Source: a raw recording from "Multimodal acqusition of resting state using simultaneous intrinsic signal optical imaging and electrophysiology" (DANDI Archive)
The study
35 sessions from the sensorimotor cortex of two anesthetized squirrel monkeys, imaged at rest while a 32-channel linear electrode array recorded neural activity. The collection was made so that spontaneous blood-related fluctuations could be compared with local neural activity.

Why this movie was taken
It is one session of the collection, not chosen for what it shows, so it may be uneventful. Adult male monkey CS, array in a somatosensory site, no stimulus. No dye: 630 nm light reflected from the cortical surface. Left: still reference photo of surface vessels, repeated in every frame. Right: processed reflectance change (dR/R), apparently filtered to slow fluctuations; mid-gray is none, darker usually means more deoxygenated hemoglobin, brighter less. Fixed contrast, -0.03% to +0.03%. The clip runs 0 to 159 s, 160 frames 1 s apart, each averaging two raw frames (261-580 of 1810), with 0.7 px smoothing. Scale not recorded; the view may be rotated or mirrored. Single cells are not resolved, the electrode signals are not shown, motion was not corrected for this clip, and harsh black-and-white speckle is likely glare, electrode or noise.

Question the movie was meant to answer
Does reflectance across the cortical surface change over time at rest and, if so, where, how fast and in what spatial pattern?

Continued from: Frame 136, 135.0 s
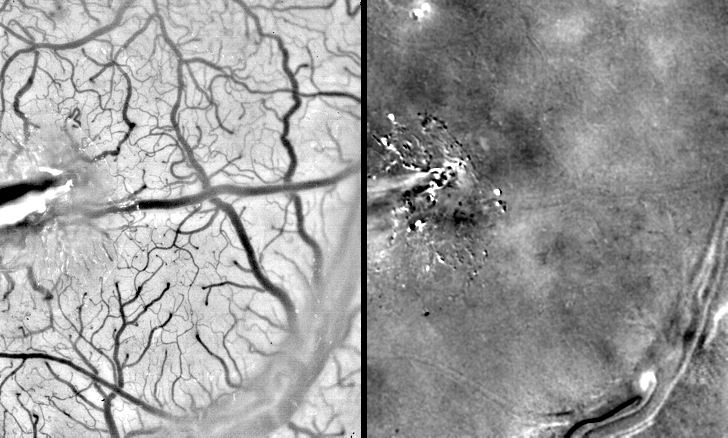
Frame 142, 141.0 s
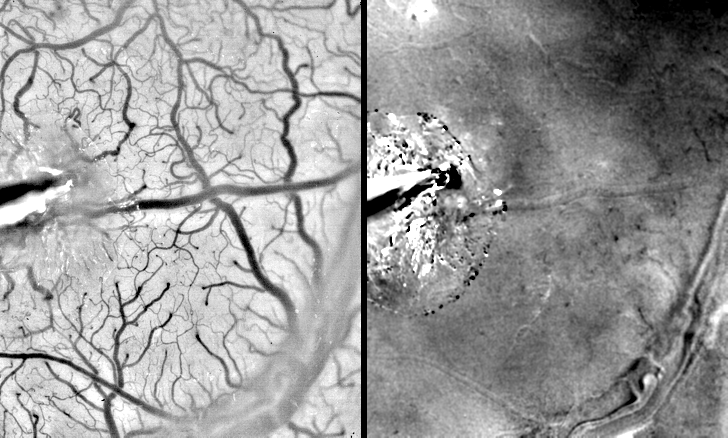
The cortex beside the array deepens its deoxygenation once more and then recovers, while the far corner beyond the long vein begins a new episode. The compact focus left at 135 s darkens in place until 137-138 s, so it was the start of a second dip. Staying put weakens the reverse-wave reading and favors a local site where neurons outpace supply or arterioles constrict. By 141 s it has faded to a faint strip.

The corner darkens from 138-139 s and reaches the display limit by 141 s. Intervening tissue stays lighter, so no front is seen crossing. The corner was also strongly dark near 112 s and less so near 58 s, intervals too uneven to call a rhythm.

Near the margin, tissue brightens by 138-140 s as a diffuse crescent inside the curve of the main fine limb, while the fine vessels themselves are faintly dark. Here tissue and vessels part company: the vessels may already be filling or carrying more deoxygenated blood as the tissue is best supplied. However, glare surges and vessel edges sharpen from 138 s, so movement may contribute to the crescent, to these lines and even to the field-wide gradient.

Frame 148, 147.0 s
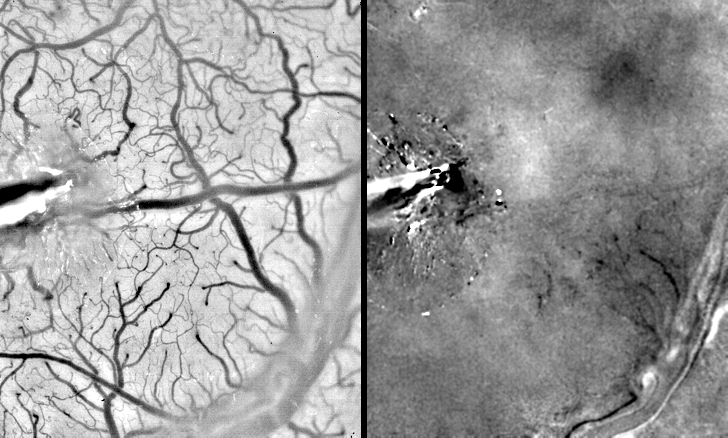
The cortex repeats its far-corner episode while tissue at the array tip passes from deficit to surplus. The corner's deoxygenation peaks around 143 s, then clears from its outer edge, leaving a compact focus between the oblique and long veins at 147 s. This resembles the 111-116 s sequence, about 30 s earlier, but two episodes do not establish a rhythm. The focus stays in place, favoring late recovery of a local site over a wave.

At the array tip, the last dark strip vanishes by 144 s and the same tissue brightens through 146 s. Arterioles are probably delivering more oxygen than neurons use, giving the overshoot missing at 28 s, although filtering and removal of the field-wide signal could exaggerate it.

Near the margin, fine vessels darken clearly by 142-143 s, beginning as points and joining into a tree by 147 s, with milder tissue darkening that starts about 2 s later. Vessels lead again. The tree strengthens while glare and the transverse vein's edges subside, so movement is a weaker explanation than before; vessel filling or more deoxygenated blood fits better.

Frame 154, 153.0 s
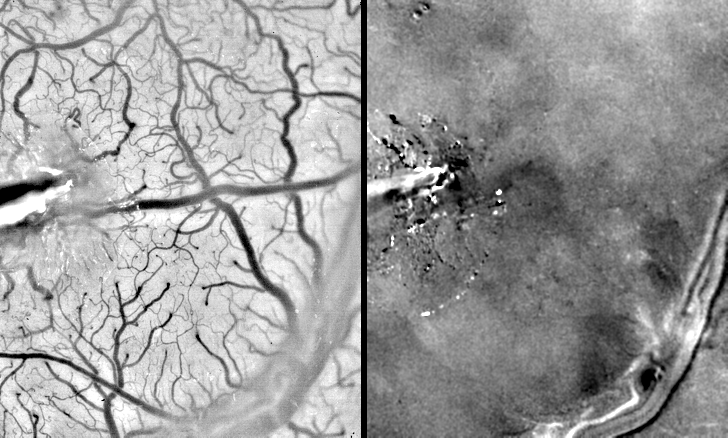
The cortex near the margin completes its vessel-then-tissue sequence. The dark tree is clear through 148 s and fades by 150 s as broad tissue darkness replaces it, strongest beside the marginal vessel at 150-151 s. A second patch grows farther along the margin, and both soften by 153 s. Fine vessels between them are already brightening from 151 s, so vessels again turn before tissue, which suits vessel filling and narrowing better than passive drainage. The marginal vessel's edges reverse around 149-150 s, so movement may shape these lines but hardly explains the patches.

The focus between the oblique and long veins clears in place by 150 s as the far corner brightens briefly. The long vein shows no clear bright trace this time, so the drainage response at 121-123 s is not repeated.

The array tip's surplus ends by 150 s. Darkness first appears beyond it, then forms an arc reaching toward the array by 153 s. This could be a short inward wave or neighbouring arteriolar or neural sites switching in turn.

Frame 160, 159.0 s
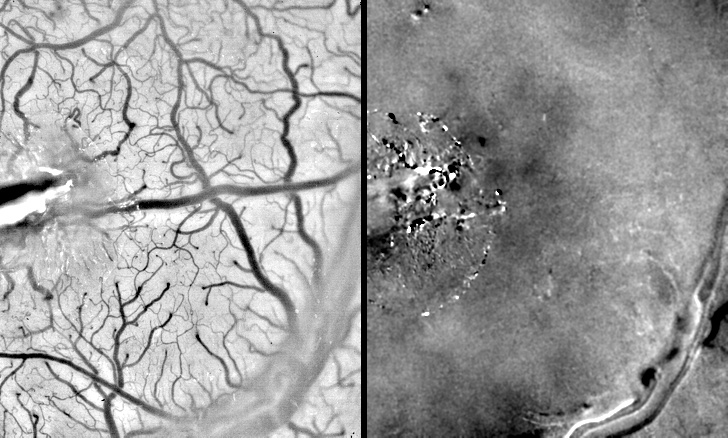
The cortex near the margin is resupplied while tissue at the array tip goes through another local deoxygenation. Fine vessels beside the marginal vessel stay bright or become clearer through 154-157 s while dark tissue pockets persist next to them. The pockets fade and surrounding tissue brightens by 159 s, again vessels before tissue, by about a second. Shifting marginal edges and a faint line along the transverse vein mean movement may sharpen this tree.

Beside the array, the arc condenses into a compact focus by 155-156 s, then weakens as diffuse darkness appears farther beyond the oblique vessel and across the transverse vein. That weakens the inward-wave reading; neighbouring neural or arteriolar sites switching in turn fits better.

The marginal upswing is still rising at 159 s. Earlier upswings at the same upper site were 11 to 27 s apart, so the margin fluctuates slowly but irregularly. Reflectance alone cannot say whether neurons or vessels set this timing.

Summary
The anesthetized cortex continually rebalances oxygen supply and use. Neurons and other cells consume oxygen, arterioles set its delivery, and venules drain the blood. At 630 nm, darkening probably reports more deoxygenated hemoglobin, although blood volume contributes. Every frame averages almost zero, so a field-wide signal was probably removed; surplus and deficit here are relative to the rest of the field.

At 0 s the electrode side is relatively oxygenated and the cortex beyond the oblique vessel is not; this contrast fades by 10 s. Tissue beside the array then swings from surplus at 12 s to deficit at 20-22 s, and recovers by 28 s. The margin deoxygenates at 28-34 s while smaller foci appear elsewhere. After a quiet phase near 48 s, episodes recur along the long vein (58 s), as a crescent beyond the array (76-80 s), at the margin (101 and 150 s), in the far corner (112 and 143 s) and beside the array (130-138 and 155 s). Fine marginal vessels repeatedly change before the surrounding tissue. By 159 s the margin is resupplied while weak deoxygenation remains beyond the array.

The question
Partly answered. Reflectance clearly changes at rest, beyond any shared signal: the regional contrast at 0 s gives way to separate foci at 34 s, a mostly lighter far territory at 84 s, a bright long vein beside a dark band at 123 s, and a diffuse dark zone near the array at 159 s. Episodes rise and fall within about 3-10 s, often beyond 0.03%, where the display clips. They favor the margin, array tip, long vein and far corner. Most grow and fade in place; two shift by about a tenth of the image width (35-43 and 73-79 s), and none proves a travelling wave. Marginal upswings at one site are 11-27 s apart, with no fixed period. Nearly all fluctuation lies between about 0.01 and 0.1 Hz, so filtering probably shapes its timing. A global blood-pressure swing cannot be excluded. Glare hides the array site, movement contaminates vessel edges, and neural cause remains unresolved.

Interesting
First, fine vessels near the margin turn about 0.9 s before the tissue beside them, in darkening and brightening alike; vessels elsewhere turn within 0.2 s of theirs. Vessel filling and narrowing could lead tissue oxygenation, contrary to simple passive drainage. Confidence is moderate: a lead of about 0.6 s remains when field-wide movement is discounted, but the tree's contrast partly follows that movement. Motion correction, vessel-diameter measurement and imaging at a hemoglobin isosbestic wavelength would test it.

Second, neighbouring territories keep their own time. Upper and lower marginal sites are opposite near 58 s yet darken together near 103 s, and the far corner darkens strongly twice, about 30 s apart. Separate arteriolar control or neural drive could explain this. Confidence is low to moderate, given so few cycles and the missing shared signal. Spectra from the full, unfiltered recording, compared with array activity, blood pressure and breathing, would test it.

Third, the long vein brightens just after the far corner at 118-125 s, suggesting drainage of that territory. Confidence is low: the vein stays bright after the corner fades, and over the movie it mostly rises and falls together with adjacent tissue. Its contrast also varies with that of the marginal fine vessels (correlation 0.67), so a shared venous change is possible. Lagged vein-tissue correlations in uncorrected data and flow imaging could test it.

